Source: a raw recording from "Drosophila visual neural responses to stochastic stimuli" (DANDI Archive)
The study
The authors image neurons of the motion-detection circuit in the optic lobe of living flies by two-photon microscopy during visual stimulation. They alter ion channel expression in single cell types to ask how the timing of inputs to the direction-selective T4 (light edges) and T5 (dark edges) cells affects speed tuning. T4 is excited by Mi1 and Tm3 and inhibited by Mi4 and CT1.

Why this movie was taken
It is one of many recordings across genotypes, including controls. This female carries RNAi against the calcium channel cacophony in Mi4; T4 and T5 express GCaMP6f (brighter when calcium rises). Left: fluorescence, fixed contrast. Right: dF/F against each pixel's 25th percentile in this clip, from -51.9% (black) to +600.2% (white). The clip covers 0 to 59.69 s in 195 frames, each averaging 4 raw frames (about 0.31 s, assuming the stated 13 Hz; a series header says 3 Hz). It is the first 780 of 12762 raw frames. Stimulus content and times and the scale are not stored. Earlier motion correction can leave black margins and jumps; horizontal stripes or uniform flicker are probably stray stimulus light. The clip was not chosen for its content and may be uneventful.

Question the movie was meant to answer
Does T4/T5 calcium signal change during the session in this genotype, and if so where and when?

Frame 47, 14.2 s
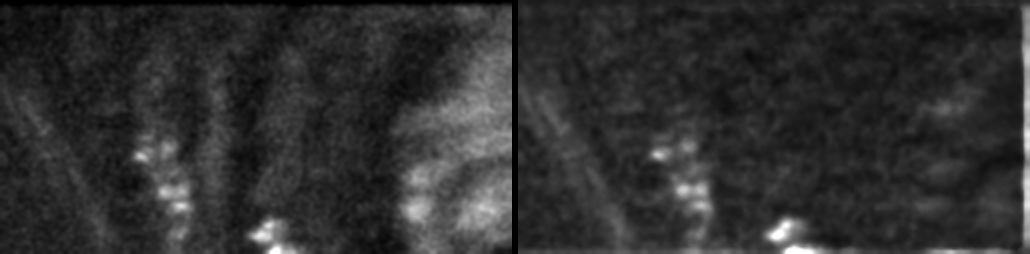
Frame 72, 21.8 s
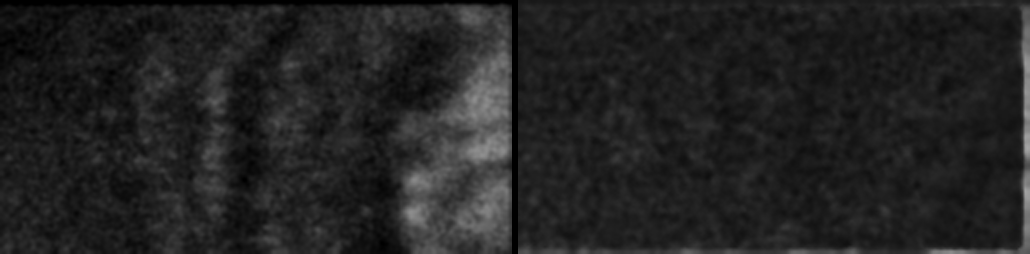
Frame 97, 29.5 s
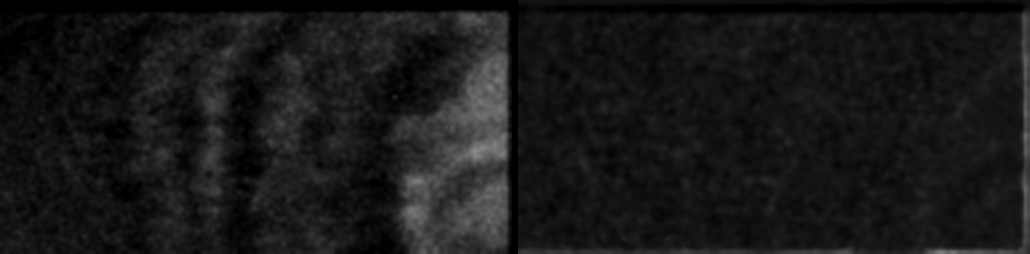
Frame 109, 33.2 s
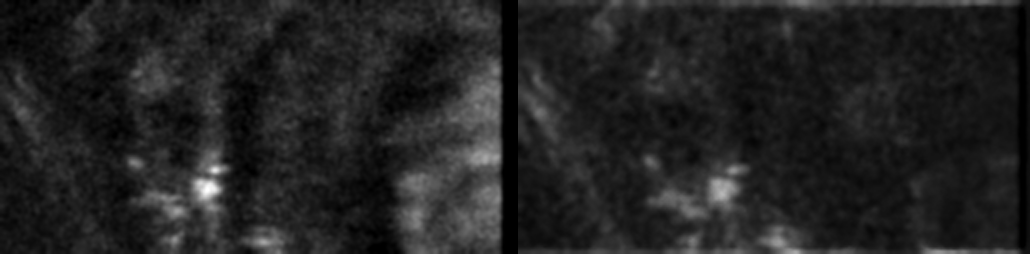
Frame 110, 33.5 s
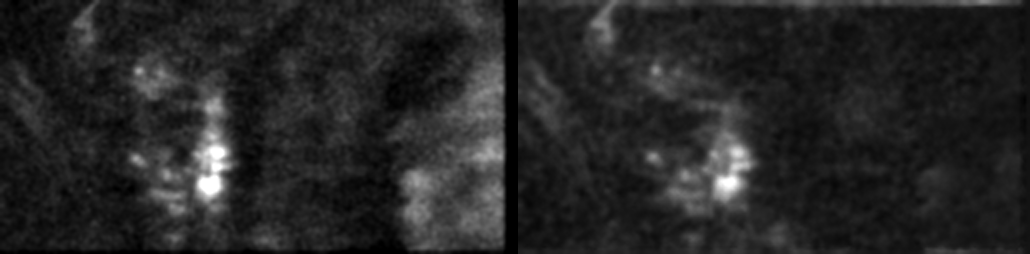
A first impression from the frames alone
One bouton-sized spot recurs in opposite-direction episodes and between them. Seen in frames: a spot at nearly the same place in the close-up is lit at 14.2 and 15.1 s, again weakly at 18.5 and 23.7 s, then at 33.2, 33.5, 33.8 and faintly 34.2 s while the main wave runs the opposite way; a faint streak lies there at 45.8 s. Neighbouring outer-layer spots are much more episode-specific. Established: terminals in one layer should share a preferred direction and be nearly silent to the opposite one. Inference: this could be a weakly selective or easily excited cell, a varicosity of a passing fibre belonging to another subtype, or different boutons that happen to overlap. With cacophony reduced in Mi4, a T4 cell lacking null-direction suppression is one possibility, not a conclusion.

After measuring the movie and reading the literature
Some fly motion-cell endings answer opposite edge directions
In one fly, three neighbouring spots in a layer that mainly answers edges moving one way also lit up, more weakly, during the clip's single probable bright edge moving the opposite way, and neither the exact cells nor the cause can be told from this clip.

Not tested, and needed: a second opposite bright sweep, the stimulus log, single-cell labels and matched controls. What follows rests on one fly and one such sweep.

The outer of two neighbouring motion layers mainly answers edges moving one way. The first reader saw one of its spots light in both directions. The recurrence is real, but it belongs to a small group.

Four sweeps occur; the outer layer leads in the first two, the next layer in the last two, with reversed travel. Background light rises in sweeps 1 and 3 and falls in 2 and 4, alike in six flies. I infer bright, dark, bright, dark edges, reversing after the second.

Three of three tested spots brighten by 76 to 85 units in opposite sweep 3. Their arrangement matches the end of sweep 1 at 0.92, against at most 0.53 elsewhere, and the first spot returns to within about one raw pixel with the same size and angle. Without the quiet image the match is 0.81 to 0.85, against a quiet maximum of 0.53. The 45.8 s streak differs in shape and place and may be a passing neurite; such fibres cross these strata. The 14 to 15 s signal is the forward wave decaying. Nothing shows spontaneous firing.

Opposite-to-forward ratios over 17 outer-layer maxima run from 0.10 to 0.48 for bright edges. Four of 17, all in the cluster of the second and third spots, reach 0.34 to 0.48, and give 0.09 to 0.15 for dark edges. This suggests T4 rather than T5 terminals, but the same spots also answer the forward dark edge, and a weak pattern match (0.61) appears late in the opposite dark sweep. The original spot's ratio is insecure: 0.49 in its disc, 0.17 at a maximum 8 px away, through clipping and misregistration.

The RNAi cause is not supported. Bright-edge maxima above 0.3 number 6 of 11 and 3 of 10 in two other Mi4 flies, but also 2 of 4 in the one scorable control, which shows the same bright/dark asymmetry; one Mi4 fly is as unselective for dark edges. In this fly the neighbouring layer has a similar bright-edge median, 0.15 against 0.17.

Averaging and smoothing may merge neighbouring boutons but would not create one pattern twice.

The nearest opened paper, PMC13211874, shows raised null responses in these terminals after C2 or C3 block; PMC5582866 reports selectivity of about 0.8, not 1. The source paper could not be opened. Left as new is one local example. I read it as probable ordinary scatter in selectivity.

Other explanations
1) Passing neurites or varicosities of other subtypes, about 25%. For: T4/T5 cell-body fibres cross all lobula plate strata and axons enter via the chiasm; a fibre-like streak is seen at frames 150-153. Against at 109-110: same compact shape, angle and three-spot pattern as the forward response. Not excluded without single-cell labels.
2) Different boutons overlapping by drift, about 5%. Against: 0.92 v 0.53 and ~1 raw px agreement. For: residual drift up to ~8 px; neighbouring boutons closer than the optical blur cannot be separated.
3) Spill-over from the bright next layer, about 5%. Against: A is ~70 px away, and E, between them, gains only 30 units at frame 110 v 226 forward. B/C are only ~25 px away, so some haze there is possible.
4) Focus change revealing bright boutons, about 5% for frame 110, more for the faint recurrences. For: the quiet image itself correlates 0.84, and frames 66-72 score 0.34-0.52, like quiet. Against: 0.81-0.85 after quiet subtraction and 76-85 unit rises.
5) Stray light: rejected for the main events (dark gap).
Remainder (~5%): other.

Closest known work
Nearest opened: PMC13211874. Blocking C2 and/or C3 raises null-direction responses in T4/T5 terminals and lowers selectivity, from calcium imaging with moving ON/OFF edges. Same: readout and kind of effect. Differs: feedback neurons, population averages. 
PMC5582866 (opened): selectivity averages about 0.8, not 1, in all four layers; predicts loss of null suppression on blocking Mi4. Differs: no Mi4 manipulation.
PMC7069908 (opened): review; Mi4, C3 and CT1 lie on T4's null side; blocking Mi4 reportedly left directional behaviour unaffected (Strother 2017, not opened).
PMC6797552 (opened): T4/T5 fibres cross the lobula plate strata; supports rival 1.
PMC4978522, PMC5047565, PMC6338461: search results only, not opened.
Left as new: only that one local group of spots in one Mi4-RNAi fly shows it once; no new mechanism.

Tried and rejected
Tests still missing, not runnable on this clip: repeats of the opposite bright sweep (1 here; the clip is 780 of 12762 raw frames), the stimulus log, single-cell labels, matched controls with clear layers. Global registration left errors of a few px, so local alignment was used. A script failed on a library argument and was rewritten. Registration of 15983180 hit its limit in some frames, and its layers overlap, so its ratios are unsafe. 'Spontaneous' activity: 15.1 and 18.5 s fall in the bright-screen period, 23.7 s at the start of sweep 2; none is shown to be stimulus-free. Templates were chosen after seeing the frames.
Could processing produce it? No projection is involved (one plane). Averaging 4 raw frames (0.31 s), smoothing and 2x enlargement blur and can merge neighbouring boutons, and hide sub-0.3 s timing; clipping inflates ratios. None would create the same three-spot pattern in two sweeps. The excerpt limits it to one opposite bright sweep.

